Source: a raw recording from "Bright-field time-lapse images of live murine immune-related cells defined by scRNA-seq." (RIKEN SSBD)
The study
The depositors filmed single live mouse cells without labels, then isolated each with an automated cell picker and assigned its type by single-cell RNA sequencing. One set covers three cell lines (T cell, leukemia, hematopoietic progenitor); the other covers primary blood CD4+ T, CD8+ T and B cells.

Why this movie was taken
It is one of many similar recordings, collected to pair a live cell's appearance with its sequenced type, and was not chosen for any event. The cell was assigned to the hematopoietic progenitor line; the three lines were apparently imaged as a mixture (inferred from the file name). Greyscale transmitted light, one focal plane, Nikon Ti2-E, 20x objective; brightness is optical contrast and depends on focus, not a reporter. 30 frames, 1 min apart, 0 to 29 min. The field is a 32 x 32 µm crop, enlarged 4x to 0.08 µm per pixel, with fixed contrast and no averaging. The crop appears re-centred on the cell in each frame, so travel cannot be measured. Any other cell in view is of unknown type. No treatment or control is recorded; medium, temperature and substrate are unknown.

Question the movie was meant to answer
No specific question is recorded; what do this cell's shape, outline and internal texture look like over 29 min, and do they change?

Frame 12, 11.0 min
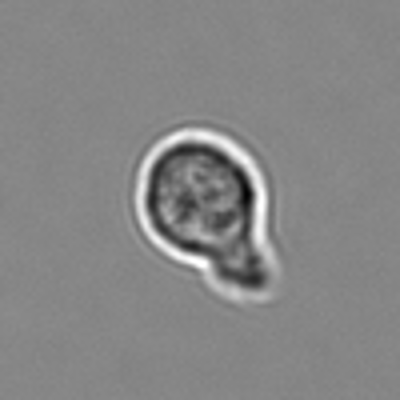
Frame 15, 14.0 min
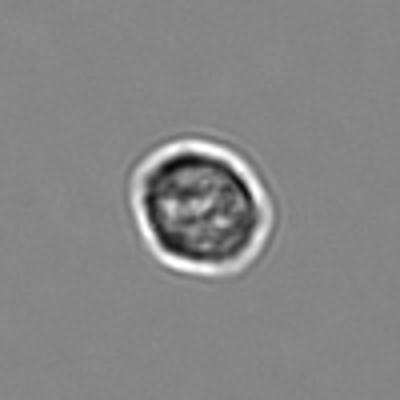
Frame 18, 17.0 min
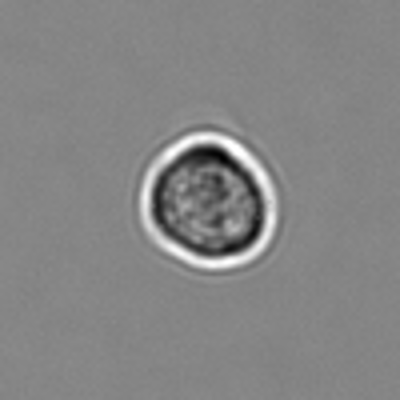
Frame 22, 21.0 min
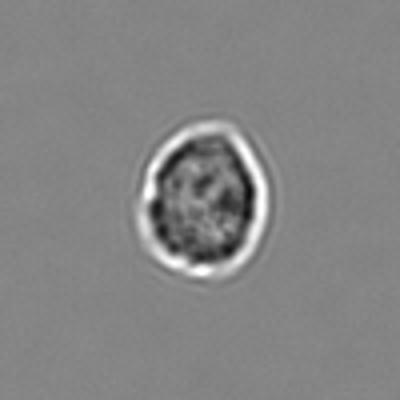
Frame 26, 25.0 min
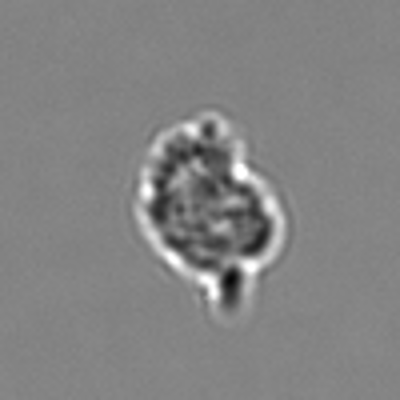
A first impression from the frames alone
Reversible switch from strong deformation to a compact state of about 12 minutes and back, without a recorded stimulus. Seen in frames: the cell withdraws its last narrow lobe between 11 and 12 min, stays near-round or shallowly deformed until 24 min, then becomes strongly deformed by 25 to 26 min. Both transitions take about one to two minutes, short compared with the compact state itself. Earlier measurements put projected area about a fifth lower in the compact phase. Inference: the cortex or its adhesion may have two metastable states (tense and rounded, or polarised and flattened), rather than remodelling at one continuous rate. One cycle in one cell cannot establish bistability.

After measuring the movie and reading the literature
A blood-progenitor cell rounds up, then deforms again
One live mouse blood-progenitor cell stopped making large lobes, stayed nearly round for about 12 minutes and then became strongly lobed again, while its position kept shifting at several micrometres a minute; none of five other cells examined did the same.

What this cannot show comes first: one cycle, in 1 of 6 cells examined, without a molecular marker or a neighbour to reveal drift. The cause is untested.

The first reader was right about the shapes. For 11 min the cell pushes out large lobes and tails. It is then nearly round from 12 to 24 min, and strongly lobed again by 25-26 min. Projected area is 106 µm² when round and 135 otherwise, axis ratio 1.10 against 1.54, and shape after matches shape before. The difference holds at four segmentation thresholds. A one-state process with the same memory seldom gives so long a round run: 0.002-0.044 with a cut chosen after the fact, 0.016-0.048 with a neutral median cut. Stricter cuts break the run to eight frames.

It is one cell. Faint background texture lets successive crops be registered, and all 28 two-step checks agree. Cropping and enlargement could not round an outline. Edges were 11 % sharper while round, so a small change of focus or height goes with the event; background brightness shows no step.

The two-state interpretation is weaker. Exit is quick, but area and lobe fraction decline over about four minutes at entry. Within the round phase, overlap between successive outlines drifts down, so the interval is not uniform. Axis ratio and circularity look two-peaked; area and overlap do not. One slowly varying activity fits as well or better. The smaller area need not mean loss of flattening, since a rounded body projects less area than a lobed one; a crude volume estimate also fell, so flattening is not excluded.

The background also gives displacement: about 6 µm/min when lobed, 1.5 at 8-12 min, then 6.4 in a nearly straight line while round. Rounding is not simple arrest. Speed does not follow lobe fraction, and lobes trail in only 12 of 17 frames, so active crawling is not shown. A cell that has let go and drifts remains plausible.

None of five other recordings repeats the cycle. Two of three progenitor cells show a different bounded episode, a broad pale lobe lasting about ten minutes.

The record reports nothing on this. Leukaemic B cells are already known to alternate between round and irregular forms within seconds, and T cells have run and stop modes. What is left is a longer round interval in one progenitor-line cell: a new case of a known kind. The uncropped fields, with neighbours as controls, would test drift and disturbance.

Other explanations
1. Detachment and reattachment, the round cell being carried by medium (about 20 %). For: straight path while round (0.99); sharper edges when round fit a change of height; the round progenitor cell plate6_12 also moves fairly straight (0.83). Against: same speed and roughly same direction when lobed, and near-stop at 8-12 min before it is round. Test needed: a bystander particle or neighbour; none is in the crop.
2. Unrecorded focus, temperature or medium change (about 9 %). For: 11 % sharper arcs. Against: no background step; focus alone cannot create or remove lobes. Test needed: other cells in the same field; not available.
3. Lobes pointing along the optical axis (about 7 %). For: bright centre and rings in frames 23-24. Against: 13 frames in succession with small, near-constant area.
4. Tracker swapping cells (about 2 %). Against: continuous path, 28/28 closures, no second cell.
5. Mitotic rounding (about 2 %). Against: 12 min, no division.
Within the committed reading: one slow process (40 %) against two metastable states (20 %), evidence above.

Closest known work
Nearest, opened: PMC3995717 (passages): chronic lymphocytic leukaemia B cells in culture have a two-peaked distribution of shape and F-actin; time-lapse shows round and irregular forms are one population in dynamic equilibrium, changing within about 20 s. Same: reversible round/irregular alternation without an applied stimulus. Differs, and all that is left as new: one mouse progenitor-line cell with a round interval of about 12 min, and displacement continuing through it.
PMC9090490 (opened, passages): T cells in collagen show run and stop modes separating at about 150 s, longer and thinner in run. Differs: 3D; here the round cell does not stop.
PMC13617278 (opened, passages): human primary progenitors on fibronectin attach, detach and migrate, with rapid interchange of shapes suggested; almost 100 µm in under 60 min. Differs: no single-cell dwell time in the passages read.
PMC4328143 (opened, passages): zebrafish progenitors switch reversibly to a polarised stable-bleb form when contractility is raised. Differs: induced, and the form is balloon-like.
PMC5747518 (opened, passages): spontaneous T cell pauses with calcium signals. Differs: pause of motility, not rounding.
PMC9563996, PMC12148041 (not opened, abstracts): spontaneous mode switching in Dictyostelium; swimming by actomyosin waves in fly fat body cells.

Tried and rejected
- Interior texture correlation as an outline-free activity measure: 0.48 compact, 0.43 before, 0.42 after; no useful difference.
- Speed against lobe fraction: Spearman 0.05, p=0.78; compact against other steps p=0.10.
- Lobe as trailing tail: 12 of 17 frames backwards, p=0.14. My first draft listed only the favourable frames; withdrawn.
- Two-component tests on siblings: area passes in plate2_4 and plate3_58 because a pale lobe enters the mask, and in plate4_28 because the faint outline breaks. Not used.
- Registration is unreliable for 12 of 29 steps of plate2_4, 6 of plate3_58 and 1 of plate6_12; plate2_4 and plate3_58 speeds are not used.
- Could the data processing produce the event? Cropping, re-centring, 4x enlargement and fixed contrast cannot turn a lobed outline round for 13 frames; no averaging or dropped frames are recorded. Re-centring hides travel and could hide a cell swap (tested). The 30 min excerpt limits the lobed phases to cut-off intervals, and 1 min sampling hides events under a minute.

